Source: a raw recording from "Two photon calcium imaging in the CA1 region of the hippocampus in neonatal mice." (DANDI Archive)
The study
The authors image CA1 in awake, head-fixed mouse pups 5 to 12 days old while recording their spontaneous movements. They ask how the activity of pyramidal cells and inhibitory interneurons relates to the pup's own movements, and whether that changes with age.

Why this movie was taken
It is one excerpt from a collection of spontaneous-activity sessions, not chosen for what it shows, and may be uneventful. Wild-type Swiss pup, postnatal day 5, CA1 pyramidal cell layer. GCaMP6s (grey, brighter when calcium rises) was delivered by virus into the ventricle at birth and is expressed in both pyramidal cells and interneurons; no marker separates them. One panel, single plane, nominally 1 µm per pixel. 170 frames, about 0.35 s apart, from 0 to 59.48 s; each averages 3 raw frames, so faster changes are blurred. No stimulus is given. Movements were scored separately: long movements at 7.9-13.4, 17.2-22.1 and 50.3-54.7 s; twitches at 34.0 and 41.9 s. The authors motion-corrected the data, but body movements can still shift the focal plane. Edges trimmed, light smoothing, fixed contrast, gamma 0.8, no bleaching correction.

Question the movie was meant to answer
Does fluorescence change in CA1 during the minute, where and when, and do any changes bear a relation in time to the pup's movements?

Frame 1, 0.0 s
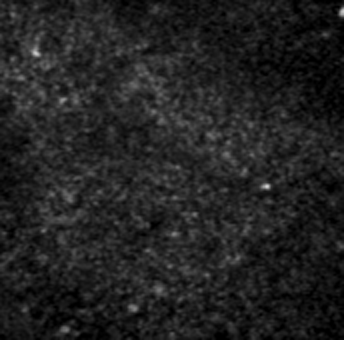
This is CA1 in a five-day-old pup, a circuit still being wired. Pyramidal cell bodies are packed into a layer, with interneurons scattered among and around them, and their dendrites and axons fill the gaps. When a neuron fires, calcium enters through voltage-gated channels and GCaMP6s brightens, then fades over a second or more, so a burst outlasts its spikes and single spikes may be missed. In other work on neonatal rodents, twitches and longer movements send sensory feedback that reaches the hippocampus, probably via entorhinal cortex, and often triggers early sharp waves and synchronous firing. Local GABA can at this age depolarize neurons yet still restrain the network. The recording asks whether CA1 calcium follows the pup's spontaneous movements.

At this moment the pup is at rest, almost 8 s before the first scored movement, and the layer looks quiet: most of the tissue gives only a dim, grainy resting signal, with few clearly outlined somata. A handful of small isolated spots are brighter. They could be active cells or processes, or simply strongly expressing ones, and a single frame cannot separate these. Nor can it tell pyramidal cells from interneurons. The patchy haze probably reflects uneven expression and out-of-focus neuropil.

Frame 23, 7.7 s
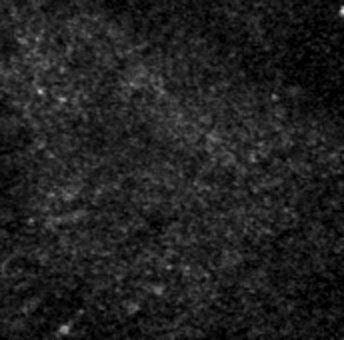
The network stays quiet at rest, with calcium signals in a few separate sites rather than a shared event. The brightest isolated spot in the right half of the layer, lit at 0 and 1.4 s, dims by 2.5 s and has sunk into the background by about 5 s. The surrounding tissue does not fade with it, so a loss of focus is unlikely. This answers the doubt in the first note: the spot was an active cell or process, not simply a strong expresser. Its slow fall fits calcium clearance and GCaMP6s decay after a burst, probably one that began before the recording.

A small spot on the opposite side of the layer also fades within about 4 s, and one near it appears at about 5 s. Another, at the lower edge, brightens at about 6 s. With no scored movement yet, this sparse, unsynchronized activity probably reflects ongoing local firing. The next movement begins just after this frame.

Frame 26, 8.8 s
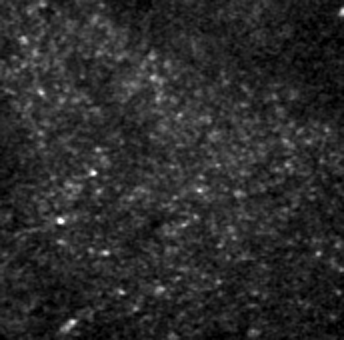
CA1 shifts from scattered local firing to a shared recruitment, beginning about half a second after the pup starts its long movement at 7.9 s. The network is still dim at 8.1 s. By 8.4 s a few cells or processes in the left and central layer begin to brighten, and by 8.8 s the same sites are much brighter and many others across the layer have joined, with the haze between them rising too. Spikes probably opened calcium channels in many neurons almost together, and GCaMP6s is still climbing. This order fits sensory feedback from the movement driving CA1, though one onset cannot prove cause.

A focal shift could contribute: a thin process at the left edge emerges at 8.1 s, before the broad rise, and the bright spot at the lower edge becomes elongated. Yet a dark gap in the layer stays in place while nearby spots brighten in successive frames, which favours real calcium entry for most.

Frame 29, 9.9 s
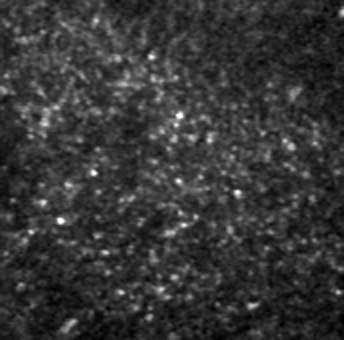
The shared response keeps building about two seconds into the long movement, and neurons join in sequence rather than in one volley. Cells or processes that lit by 8.8 s in the left layer stay bright. One in the upper central layer strengthens at 9.2 s, and others in the centre and to its right follow at 9.5 s. By 9.9 s a cluster of small neighbouring sites is lit beneath the central one. Sustained movement feedback, perhaps amplified by local recurrent and depolarizing GABA input, could stagger the firing this way, and GCaMP6s sums the spikes.

Focal movement now weighs more than it did at 8.8 s. In the upper left, thin processes emerge while an earlier bright spot stretches and is lost within about 0.7 s, and a central spot also vanishes by 9.9 s, both fast for GCaMP6s decay. These thin processes could be active dendrites or axons, or newly in focus. The steadiest evidence for calcium entry is the sites that brighten and hold position beside unmoved neighbours.

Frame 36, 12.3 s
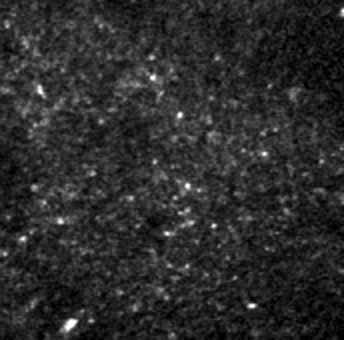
The shared CA1 response subsides while the pup is still moving, so calcium does not simply track movement for its full duration. Across the layer, the haze and many small sites fade gradually from about 10.6 s; one bright site left of centre dwindles over some two seconds, a pace that fits calcium clearance and GCaMP6s decay after firing falls off. Sensory feedback may have weakened, or local inhibition and synaptic fatigue may have curbed the network; the movie cannot separate these.

Firing probably continues in a minority. A central site stays bright in the same place, which makes a wholesale loss of focus unlikely to explain the fading. From about 12.0 s, the elongated structure at the lower edge brightens sharply without changing place, and a small site in the upper left does too. These late calcium rises are probably separate bursts rather than a second shared wave, though a slight focal shift could still contribute at individual sites.

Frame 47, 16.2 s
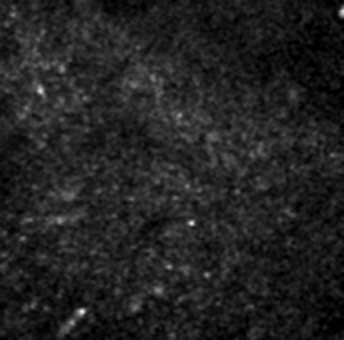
CA1 drifts back toward rest as the pup stops moving at 13.4 s, but the decline is continuous with the fall that began near 10.6 s, so the end of movement adds no obvious step or rebound. Most sites that lit during the movement fade in place over one to three seconds, consistent with little new firing while calcium is cleared and GCaMP6s releases it. The unchanged bright spot at the upper right corner argues against a general loss of signal.

A few neurons or processes depart from this trend. One in the lower central layer, faint at 12.3 s, flares at 13.4 s just as movement ends, then decays over about two seconds, probably a local burst. Another, beside the dark gap, still glows at 16.2 s, suggesting continued firing or slow clearance.

The structure at the lower edge dims into a thin, beaded strand, probably a dendrite or axon. A faint process also emerges at the left, so a small focal change as the pup settles may contribute to both.

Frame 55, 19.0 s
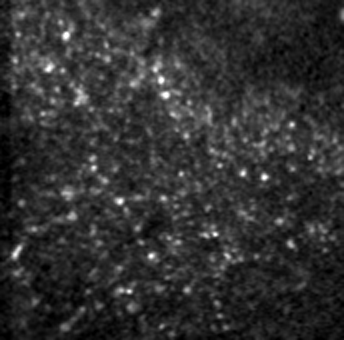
CA1 is broadly recruited again as the pup begins its second long movement at 17.2 s, and this repeat strengthens the link with movement suggested at 8.8 s. The layer first returns close to its resting level: the last active site beside the dark gap fades by 17.6 s. A few small sites, mostly toward the right, light at 17.9 s, and the haze begins to rise at 18.3 s. Recruitment is still modest at 18.7 s, then surges by 19.0 s, when the number of bright cells or processes roughly triples within one 0.35 s step. The lag of about 0.7 s to the first sites suits sensory feedback recruiting neurons that then excite one another, although a central drive for both movement and firing is possible.

Tissue displacement contributes too, and may have delayed or sharpened the apparent surge. Detail blurs at 17.6 s, the lower strand dims abruptly, the lower layer darkens at first while the upper left brightens, the usually steady upper right spot weakens at 18.7 s, and a dark strip opens at the left border by 19.0 s. Individual new spots may therefore have entered focus, but by 19.0 s haze has risen in every part of the layer, favouring calcium entry overall.

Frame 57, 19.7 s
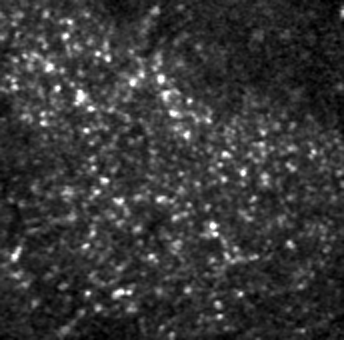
CA1 recruitment is still building about 2.5 s after the second long movement began, again with a staggered rise like the one at 9.9 s. Several cells or processes in the upper central layer brighten stepwise at 19.4 and 19.7 s, beside a neighbour that was already bright and barely moves. A cluster in the upper left and a site right of the dark gap do the same. Their steady positions favour calcium entry, probably from continued firing that GCaMP6s sums. A thin, branching chain also becomes clearer below the site beside the gap; it may be an active dendrite or axon.

Tissue motion still confounds part of this. The dark strip at the left border closes by 19.4 s and fine detail sharpens, so some spots may simply have returned to focus. Two bright sites on the right fall sharply within 0.4 s, faster than GCaMP6s usually decays, so they probably shifted out of the plane rather than stopped firing.

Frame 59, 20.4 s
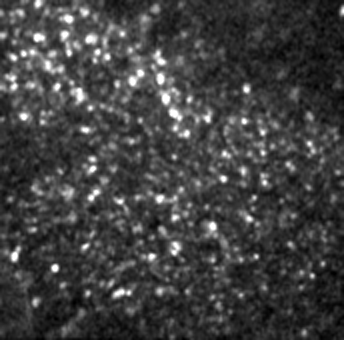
CA1 recruitment intensifies about three seconds into the second long movement, past the point where the first response had begun to fade (2.7 s after onset). The time course is therefore not fixed by movement onset; feedback strength or network excitability may set it. The strongest gain is in the upper left layer, where many small cells or processes brighten over 20.1 and 20.4 s while their neighbours largely keep their spacing. Sites along the upper central row also strengthen, and a compact site below the dark gap rises in place. These stepwise increases suggest repeated firing, with local excitation probably helping to recruit neighbouring neurons.

Two more isolated sites, in the lower left and at the edge of the dim upper right region, brighten in turn, consistent with new bursts. The branching chain right of the gap stays in place and merges into a smoother line that leads from the bright site beside the gap, which strengthens the reading of a dendrite or axon attached to an active neuron. A focal shift contributes elsewhere: a spot near the lower edge drops within 0.35 s, faster than GCaMP6s decays, and a faint line emerges at lower left.

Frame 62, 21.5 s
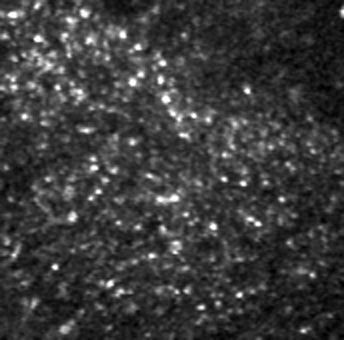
CA1's second shared response passes its peak while the pup is still moving, as the first one did. From 20.8 s, many sites in the upper left layer and along the upper central row dim, mostly in place, and by 21.5 s several in the right layer have faded too. This decline begins about 3.6 s after onset, against 2.7 s the first time, so waning drive, inhibition or synaptic fatigue probably ends the response before movement does. The fall is partial, and GCaMP6s outlasts spikes, so firing probably dropped somewhat earlier.

Some neurons or processes go against the trend. Just above the dark gap, a site beside an already bright one brightens by 20.8 s, and the two remain joined by a bright segment, perhaps one active process. Another, in the left layer, strengthens from 21.1 s, suggesting a later burst.

A focal shift still contributes: a thin process emerges beside that left site, and a compact lower left spot becomes a faint strand.

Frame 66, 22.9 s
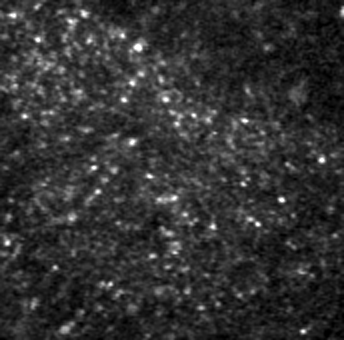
The second shared response keeps subsiding as the pup stops moving at 22.1 s. The fall began while the pup was still moving, so stopping again brings no shared rebound. Many sites in the upper left, central and right layer dim over 21.8 to 22.9 s, mostly in place, as expected when firing wanes and calcium is cleared.

A few neurons or processes instead brighten around the stop. One on the upper central row grows brighter and wider from 22.2 s, and one in the right layer appears faintly at 22.2 s and is bright at 22.5 s. Another emerges left of the row at 22.2 s and persists. These are probably separate bursts, like the one after the first movement.

Settling tissue could contribute: an elongated left site and an isolated one in the dim upper right drop sharply between 21.8 and 22.2 s, fast for GCaMP6s decay. By 22.9 s a faint ring adjoins a bright site on the row, probably a soma whose nucleus excludes GCaMP6s.

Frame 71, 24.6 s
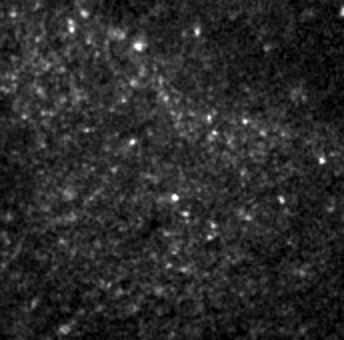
CA1 returns toward rest in the 2.5 s after the movement ends, with the shared response giving way to sparse local activity, much as it did after the first movement. Many sites in the upper left, left-central and lower layer fade over 23.2 to 24.6 s, while the bright sites at the upper central row and right margin hold position, so calcium clearance and GCaMP6s decay explain this better than a general loss of focus.

A few sites rise against the decline. One just above the layer builds from a faint glow at 23.6 to 23.9 s to a bright spot at 24.6 s, and another right of the dark gap emerges at 23.6 s beside a fading neighbour. These staggered rises are probably separate local bursts, with no scored movement to drive them.

Above the gap, the right site stays lit while its partner and the joining segment fade, so they may be separate processes, or unevenly active parts of one. The ring on the upper row, about 12 µm across, fades in place with its neighbours and is faint by 24.6 s. A fading ring of that size still fits a soma whose calcium is being cleared.

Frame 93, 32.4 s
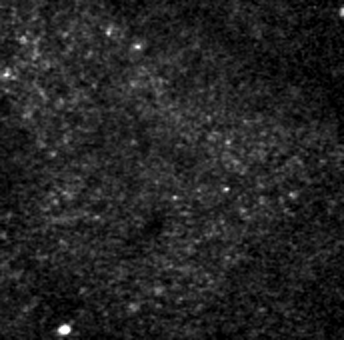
CA1 settles into rest over the first several seconds after the second movement, and the shared response gives way to a few independent bursts. Most active sites in the central and right layer fade in place between 24.6 and 28.5 s. A site on the upper row that lit near the end of the movement outlasts them all, staying bright to about 30 s and then waning, and the one just above the dark gap stays bright until 27.1 s before weakening, so some neurons or processes probably fire longer or clear calcium more slowly.

The lower-edge structure brightens abruptly at 27.8 s and stays bright through 32.4 s, while its surroundings remain dark. Repeated firing probably sustains its calcium. It also rose at 6 s at rest and at 12 s during movement, so its activity is not tied to movement alone. Another site, right of the gap, lights by 28.5 s and is gone by 31.0 s.

A small shared event then occurs with no scored movement. From 30.6 to 31.0 s the haze rises by about 8% across most of the layer, the number of bright sites more than doubles, chiefly in the upper left and right, and the signal sinks back over about two seconds. Detail also sharpens then, but a broad rise that decays at the pace of calcium clearance favours spontaneous synchronous firing over refocusing.

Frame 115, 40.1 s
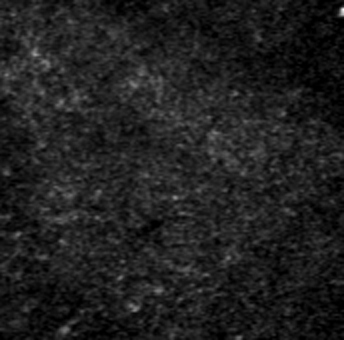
CA1 answers the twitch at 34.0 s with a weak but shared rise, far smaller than the recruitment during the two long movements. The haze is first clearly up at 34.8 s, a delay similar to that of the long movements, and peaks near 35.9 s about 15% above its level before the twitch, roughly a fifth of the first movement's rise. It lifts most of the tissue, with small sites lighting in the upper left and right layer by 35.2 to 35.5 s, then fades over about three seconds. This breadth and slow decay favour calcium entry, although detail softens at 34.1 s and some tissue displacement is likely. A twitch probably delivers a briefer or weaker feedback signal. A chance event remains possible, because a rise over half this size came at 31.0 s with no scored movement. The spot at the upper margin was already lit at 33.8 s, so the twitch did not trigger it.

Local bursts continue: a pair of adjoining upper left sites lights by about 35.5 s, stays bright to 38.0 s and fades by 40.1 s. Another at the left margin follows a similar late course.

The lower-edge structure dims in place from about 35 s over some five seconds, falling by half at much the pace of the shared responses, so its firing probably stopped or tapered around then. It again ends as a strand, which supports an active process there. By 40.1 s the layer is near rest.

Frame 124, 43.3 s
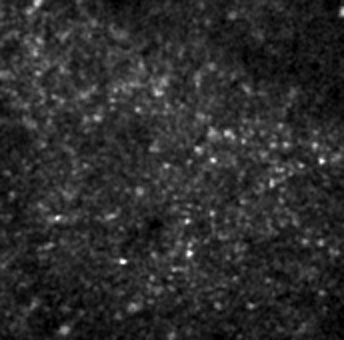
CA1 is recruited broadly after the twitch at 41.9 s, from one of its quietest states. The layer stays dim through 42.2 s. By 42.6 s a cluster of small cells or processes lights in the right layer, and by 42.9 s many more have joined in the central and upper left layer as the haze rises. The delay of about 0.7 s to the first sites matches the long movements and suits twitch feedback triggering a synchronous burst, though a coincident spontaneous event remains possible. The rise is more than twice that after the 34.0 s twitch. Such variability has a parallel: in neonatal rats, somatosensory stimulation evokes hippocampal sharp waves in only about a third of trials (PMC10217913). The two twitches may differ in feedback strength or in network readiness.

Recruitment is still spreading at 43.3 s: right-layer sites brighten in place, while one below and left of the dark gap and one to its lower right newly become bright, probably through local excitation. The gap, lower-edge spot and upper right spot hold position, favouring calcium entry, although sharper detail after 42.2 s allows some refocusing.

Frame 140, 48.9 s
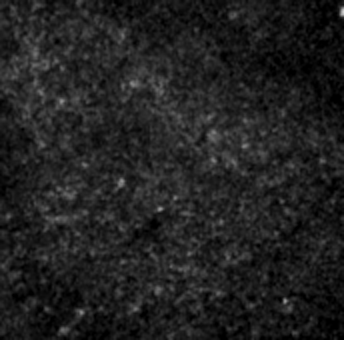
CA1 falls back to rest after the burst that followed the 41.9 s twitch, and the shared response ends without any further scored movement. Most sites in the right and central layer are already dimming by 44.3 s and fade in place to near background by about 47 s, as expected when synchronous firing stops and GCaMP6s releases calcium. The steady upper right spot and the dark gap argue against a wholesale loss of focus. The decline starts within about 2.4 s of the twitch, close to the 2.7 s of the first long movement, so the network itself, through inhibition or synaptic fatigue, probably helps limit the burst.

Neurons or processes do not all stop together. The two bright sites below the gap hold until 45.0 s, then fall, suggesting longer firing, and one to the gap's right peaks at 44.3 s. As the layer quiets, a site up and left of the gap brightens from 46.1 s to a peak near 47.9 s, when another lights just above the gap; both then dim. These are probably independent local bursts at rest.

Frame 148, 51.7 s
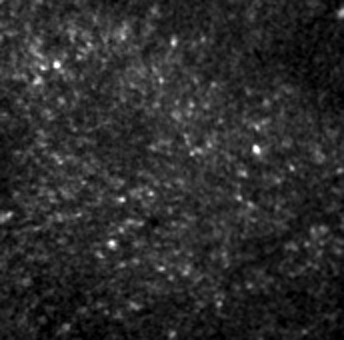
CA1 is broadly recruited again as the pup begins its third long movement at 50.3 s, so all three long movements are now followed by a shared response. The layer stays near rest until 50.3 s. By 50.7 s only a few sites have lit, chiefly one at the left margin and one in the upper left layer. By 51.4 s many cells or processes are bright in the upper left, central and right layer, and more join by 51.7 s. This delay of about 0.4 s to the first sites, then a staggered spread, repeats the earlier onsets and suits sensory feedback amplified by local excitation, although a shared central drive for movement and firing remains possible.

Three separate sites, in the right layer, below and left of the dark gap, and at the upper margin, brighten further between 51.4 and 51.7 s in nearly the same place, favouring calcium entry. Detail blurs at 50.3 s and streaks at 50.7 s, and the gap changes outline, so tissue motion probably brings some other spots into focus.

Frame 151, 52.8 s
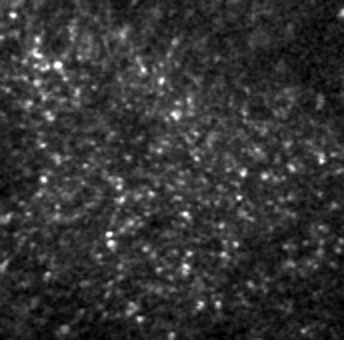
CA1 recruitment is still building 2.5 s after the third long movement began, about when the first response had started to fade, and neurons again join in steps. A cell or process in the upper central layer brightens sharply at 52.1 s and holds its place to 52.8 s, while one above it strengthens more gradually. A left-layer site emerges at 52.4 s and is brighter by 52.8 s, and a site next to the bright one below and left of the dark gap builds up beside its nearly unmoved neighbour. These stepwise gains suggest repeated firing, probably sustained by movement feedback and local excitation, that GCaMP6s sums.

The focal plane is also shifting, so the number of bright spots overstates recruitment. The brightest right-layer site fades by 52.1 s and is lost by 52.4 s, too fast for GCaMP6s decay alone. Detail sharpens at the same time, the gap becomes less distinct, and a process appears at the left edge at 52.8 s. A faint rounded outline toward the upper right at 52.4 s may be a soma newly in focus.

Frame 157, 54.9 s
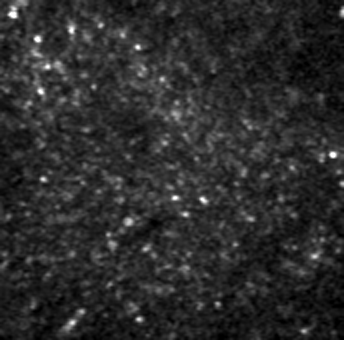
CA1's third shared response declines while the pup is still moving, as in both earlier long movements. From about 53.5 s, some 3 s after onset, many sites in the upper left, central and right layer dim, mostly in place, and the fall runs on past the stop at 54.7 s. Waning drive, inhibition or synaptic fatigue probably ends shared firing before movement does, after which calcium is cleared.

A few neurons or processes fire late and in turn. One just below the dark gap peaks at 53.5 s and fades over about a second. At 54.2 s, sites at the right margin and above and right of the gap light and persist, and a neighbour joins by 54.9 s. The lower-edge structure also brightens sharply at 54.2 s, about 4 s after onset, much as it did in the first movement; its activity at rest argues against strict movement coupling.

The pair below and left of the gap drops within 0.4 s at 53.5 s as the gap sharpens, so a focal shift probably explains that loss.

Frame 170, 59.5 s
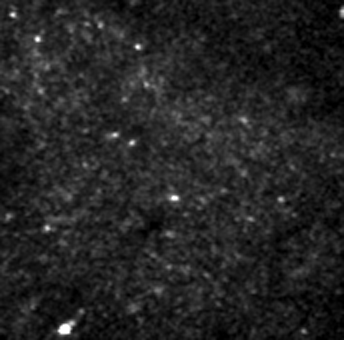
CA1 returns to sparse local firing in the five seconds after the third long movement, again without a shared rebound. The shared decline slows between about 54.9 and 56.0 s, as late bursts offset it, then resumes. Most upper left, central and right-layer sites fade in place over one to four seconds as calcium is cleared, while the upper right spot and dark gap stay put, so focus loss cannot explain the general decline.

Against this, individual neurons or processes burst in turn. The one just above the gap, already lit at 54.9 s, reaches full brightness by 55.6 s and is still bright at 59.5 s, suggesting continued firing. One in the lower left lights by 56.0 s and wanes after 57.0 s. In the left-central layer, a site lights by 57.0 s, dims, then rebrightens as its neighbour builds from 58.1 to 59.5 s. The lower-edge structure grows brightest at one end by about 58 s and stays lit, suggesting sustained firing with calcium concentrated there, although a small focal shift could contribute.

Over the minute, shared recruitment followed all three long movements and, more weakly, both twitches, while rest brought mainly local bursts and one small shared rise near 31 s: a temporal link, but not proof of cause.

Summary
In the day-5 CA1, neurons fire sparsely at rest and join in shared bursts around the pup's movements; GCaMP6s reports the resulting calcium entry and outlasts the spikes. Until 7.9 s, only a few separate sites were active. Cells or processes across the layer then lit in staggered fashion about 0.4 to 0.7 s after each long movement began (7.9, 17.2 and 50.3 s). These responses peaked 2.3 to 3.2 s after onset and then faded, while the pup was still moving. The 34.0 s twitch was followed by a weak shared rise, about a fifth of the first movement's; the 41.9 s twitch by a larger one, with first sites at about 0.7 s. A smaller shared rise at 31.0 s had no scored movement. Between events, activity returned to isolated local bursts, including repeated, sustained signals in an elongated structure at the lower edge. Movement feedback, amplified by local excitation and limited by inhibition or fatigue, probably explains this pattern; the movie shows only its timing.

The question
Yes for where and when; partly for the relation to movement. Fluorescence changes at sparse sites at rest (0.0, 16.2 s), and at many sites in the upper left, central and right layer around movement (8.8 to 10.2, 18.7 to 20.4, 35.2 to 35.9, 42.6 to 43.6, 51.0 to 52.8 s). The region beyond the layer at upper right has few bright sites and stays the dimmest, but its haze rises with each shared event. Broad rises followed all five scored movements, strongly for the long ones and unequally for the twitches; one small rise did not. A second recorded minute from this pup agrees: a rise began about 1 s after each of five scored bouts, and one more came without any. The temporal link is therefore strong but not exclusive. In neonatal rats, somatosensory stimulation evokes hippocampal sharp waves about 0.19 s later, in about a third of trials (PMC10217913), which would fit both the lags and the unequal twitches. Tissue shifts at 17.6 to 19.0 and 50.3 to 50.7 s inflate or hide some sites, cell types are unmarked, and cause cannot be established.

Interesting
1. About four in ten of the 60 brightest sites at 24.6 s are bright again at 57.7 s (2 to 3% expected by chance), both several seconds after long movements began: among them sites along the upper left and upper row, just above the dark gap and in the right layer. The three movement peaks share far fewer sites (0 to 13%), and the 43.3 s set shares about 13% with the late ones. This could mean recurring late-firing groups. Confidence is moderate for the recurrence and low for the grouping, because the same focal plane may simply have returned once movement waned. Volumetric imaging with a calcium-independent marker over many movements would test it.

2. Shared firing wanes before movement ends. Network inhibition or fatigue may set burst length; in neonatal rat CA3 slices, GABA(B) receptors and activity-dependent potassium currents help end population bursts (PMC5487389). The timing is fairly secure, the mechanism in this pup is not. Silencing local interneurons during movement, with electrical recording, would show whether bursts lengthen.

3. Most active sites are compact or strand-like, with a typical width of about 6 µm, roughly half the diameter of the ring on the upper row (about 12 µm, 21.8 to 24.3 s) that is probably a soma. Much of the signal may come from dendrites, axons or parts of somata. Confidence is moderate; sparse labelling or soma-targeted GCaMP would decide.

